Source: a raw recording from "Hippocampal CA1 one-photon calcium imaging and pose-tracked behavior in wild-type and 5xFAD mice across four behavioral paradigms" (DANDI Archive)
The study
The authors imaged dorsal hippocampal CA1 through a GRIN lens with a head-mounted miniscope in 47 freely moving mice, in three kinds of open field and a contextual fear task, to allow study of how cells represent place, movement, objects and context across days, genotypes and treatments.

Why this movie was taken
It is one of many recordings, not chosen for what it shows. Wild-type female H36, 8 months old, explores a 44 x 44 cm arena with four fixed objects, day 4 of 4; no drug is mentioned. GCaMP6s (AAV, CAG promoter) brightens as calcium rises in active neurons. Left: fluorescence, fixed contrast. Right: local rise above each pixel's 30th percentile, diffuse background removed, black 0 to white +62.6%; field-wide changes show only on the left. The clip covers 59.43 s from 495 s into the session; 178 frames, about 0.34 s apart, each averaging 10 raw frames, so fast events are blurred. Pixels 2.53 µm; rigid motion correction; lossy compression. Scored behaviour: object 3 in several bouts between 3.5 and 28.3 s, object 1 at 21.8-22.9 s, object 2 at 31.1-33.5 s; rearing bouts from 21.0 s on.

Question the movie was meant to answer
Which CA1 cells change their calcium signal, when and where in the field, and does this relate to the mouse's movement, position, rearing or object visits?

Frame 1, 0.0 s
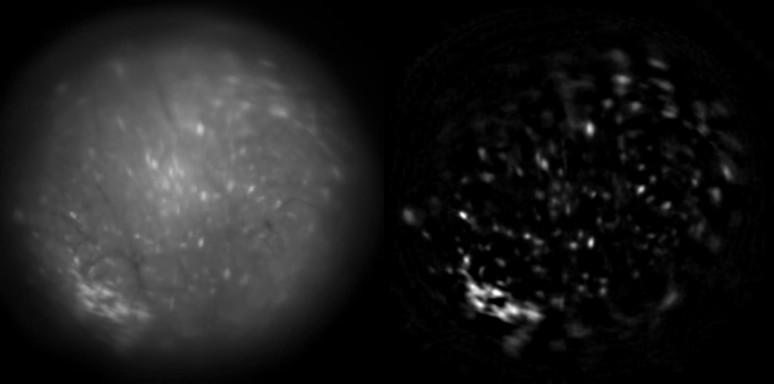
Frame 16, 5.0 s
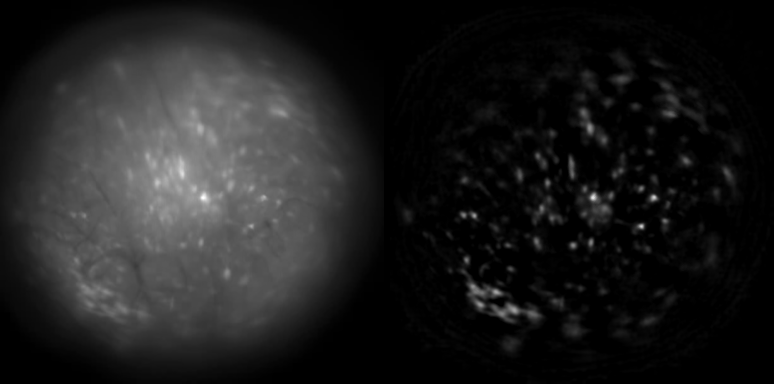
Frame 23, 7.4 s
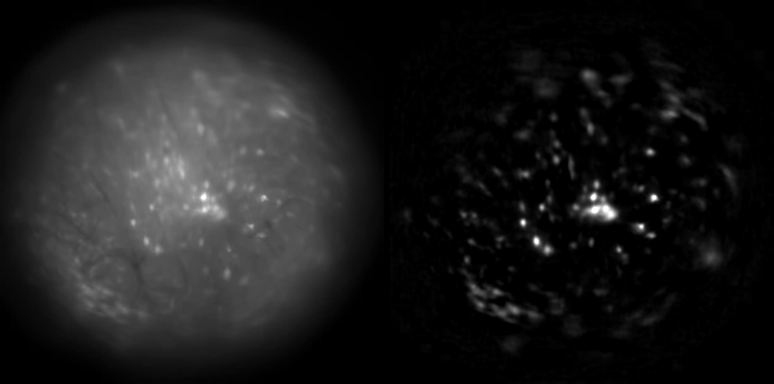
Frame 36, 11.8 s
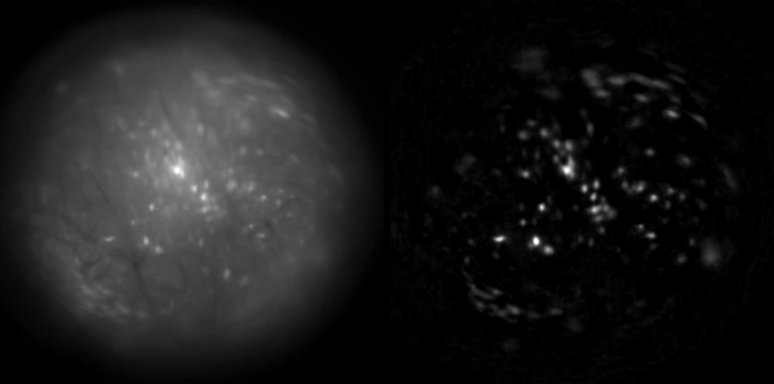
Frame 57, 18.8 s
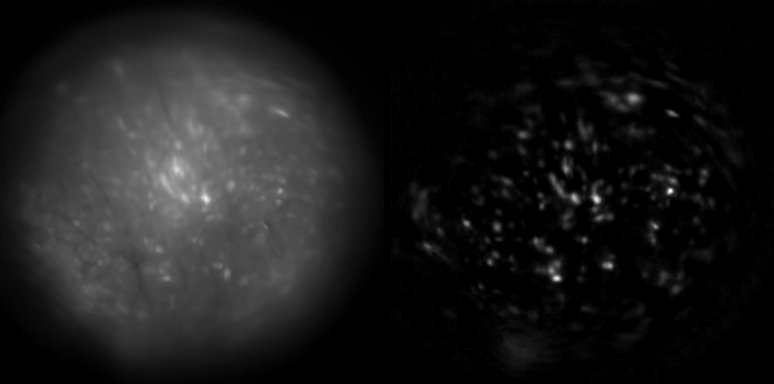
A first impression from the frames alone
The opening mesh looks like the late stage of the same kind of event, implying recurrence at one site. At 0 s a mesh of elongated, connected lobes is already high and fades together over more than 10 s. At 56.7-59.4 s the late patch breaks into similar elongated lobes at roughly the same site. The shared place, texture and slow fade suggest that the mesh is the tail of an earlier wave, so this tissue may recur after about a minute. The onset of the first event was not recorded, so this is inference.

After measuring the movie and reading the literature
Recurring calcium patches near a lens edge
In one mouse, a glowing mesh that fades at the start of the clip is probably the end of a slow local calcium wave, and a second patch about 48 s later covers much of the same area; whether the same cells light up twice could not be shown.

First, what could not be tested. The clip holds no frames before 0 s, so the opening mesh has no recorded onset. The rest of the session is unavailable, so two events give no interval. Nothing here identifies the cells or the cause.

What is seen: a lobed mesh fades as a unit with a time constant of 8.7 s and is silent from about 27 to 48 s. A second patch then starts just outside its left end, spreads rightward, saturates the display and breaks into lobes. It covers 80% of the mesh area, with centroids about 58 µm apart. So one pair of events overlaps in place.

What failed: the match of fine lobes. The raw correlation of 0.31 looked above chance. Once static brightness is removed it is 0.10-0.21 with shift p of 0.058-0.24, and the mesh matches the end of the day-3 movie just as well (0.29), although that movie's patches lie elsewhere. Four of 14 mesh lobes coincide with late lobes, but 3 of those 4 sit on static bright spots and significance is lost at stricter thresholds. Shared cells are therefore not shown.

That the mesh is a wave tail rests on one internal comparison: the upper-right event, the only one with onset and tail recorded, passes from smooth patch to lobes and fades with tau 7.4-8.4 s. Against this, 46 isolated transients reach similar values (median 5.5 s, 90th percentile 10.2 s).

The firmest recurrence is elsewhere. The upper-right patch appears in 2 of 2 movies of this mouse, a day apart, at centroids 0.7 px from each other. The lower-left day-3 patch is about 190 µm from the day-4 one. Among 4 other mice, none has a patch above 10,000 µm2, but 2 have patches of 8,500-9,300 µm2, as large as the smaller day-3 patch. One minute each is a weak test of absence.

Processing: ten-frame averaging blurs onsets, one-photon scatter smooths and enlarges patches and inflates speed, clipping hides the late peak, and excerpting removes the mesh onset. A steady 9 s local decay is not something averaging or rigid registration would make (inference); the measurements use the left panel, not the background-subtracted one.

The nearest known result, PMC11265795, reports slow confined Ca2+ microwaves after AAV indicator expression, including repeats in one field. Apparent speed here, 39-54 µm/s, exceeds its 5-25 µm/s. This mouse is best read as a further case, under CAG and one-photon imaging. Cause is inferred.

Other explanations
1. One-off co-active cluster of neighbouring cells at clip start, not a wave: 18%. For: isolated cells can fade as slowly; 2 of 4 other mice show smaller multi-lobe patches; the mouse moved at 3-10 cm/s in the first 4 s (metadata). Against: contiguous mesh, uniform decay, and a recorded event with an equal tail.
2. Motion, focus or bleaching makes the mesh: 3%. For: the field is brighter at 0 s (53 against 46-50). Against: a high-passed template decays smoothly, centre and upper-right traces do not; largest shift 1.4 px (metadata).
3. Lobe match is tissue texture and scatter, not shared cells: 65%. For: partial r 0.10-0.21, p 0.058-0.24; equal match to day 3. Against: quiet windows show no such match, and the small-tolerance lobe count is above its shift null.
4. Seizure or spreading depolarization: 5%. Against: confined to about 0.2 mm, with continued exploration; kainate waves raise global fluorescence.
5. Astrocyte waves: 10%. CAG allows non-neuronal expression (established knowledge); untestable here.
These address different parts of the claim and do not sum to 1.

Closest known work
Nearest: PMC11265795 (opened). AAV-synapsin GCaMP/R-CaMP gives aberrant Ca2+ microwaves in CA1 and CA3, 200-300 µm wide, 5-25 µm/s, non-rhythmic, plateau-like; the Fig. 1c caption describes two waves 6 s apart in one field. Same: CA1, wild-type, GCaMP6s, about 1x10^13 vg/ml, confined slow patches, repeats in one field within a minute. Different: CAG promoter, AAV-DJ, 300 nl, one-photon GRIN lens, freely moving, apparent speed 39-54 µm/s (above their range). What is left as new: a CAG/miniscope example, and one patch site revisited on consecutive days in one mouse; I found no same-site or same-cell test in the passages read.
PMC4770289 (passages opened): kainate-evoked CA1 waves under a miniscope, +218% global fluorescence, 31 s half-width. Drug-evoked and far larger.
PMC8775446 (passage opened): AAV-DJ-CAG-GCaMP6s in CA1, 500 nl; the word search returned only its injection passage, so no waves were found described.
PMC10998915 (abstract opening only): GCaMP6s in dentate gyrus induces seizures.

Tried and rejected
Lobe-map correlation as proof of shared cells: rejected after the texture control. Slow fade as a signature of waves: rejected, isolated cells span 3.8-10.2 s. Travelling decay in the mesh: none along x. Upper-right front speed: plane fit R2 0.07, unusable. First scan of other movies was dominated by lens-edge and field-wide brightness changes; repeated with mask and median subtraction, where it recovers the known events in the main movie. My earlier statement that no other mouse had a comparable patch was too strong and is withdrawn.

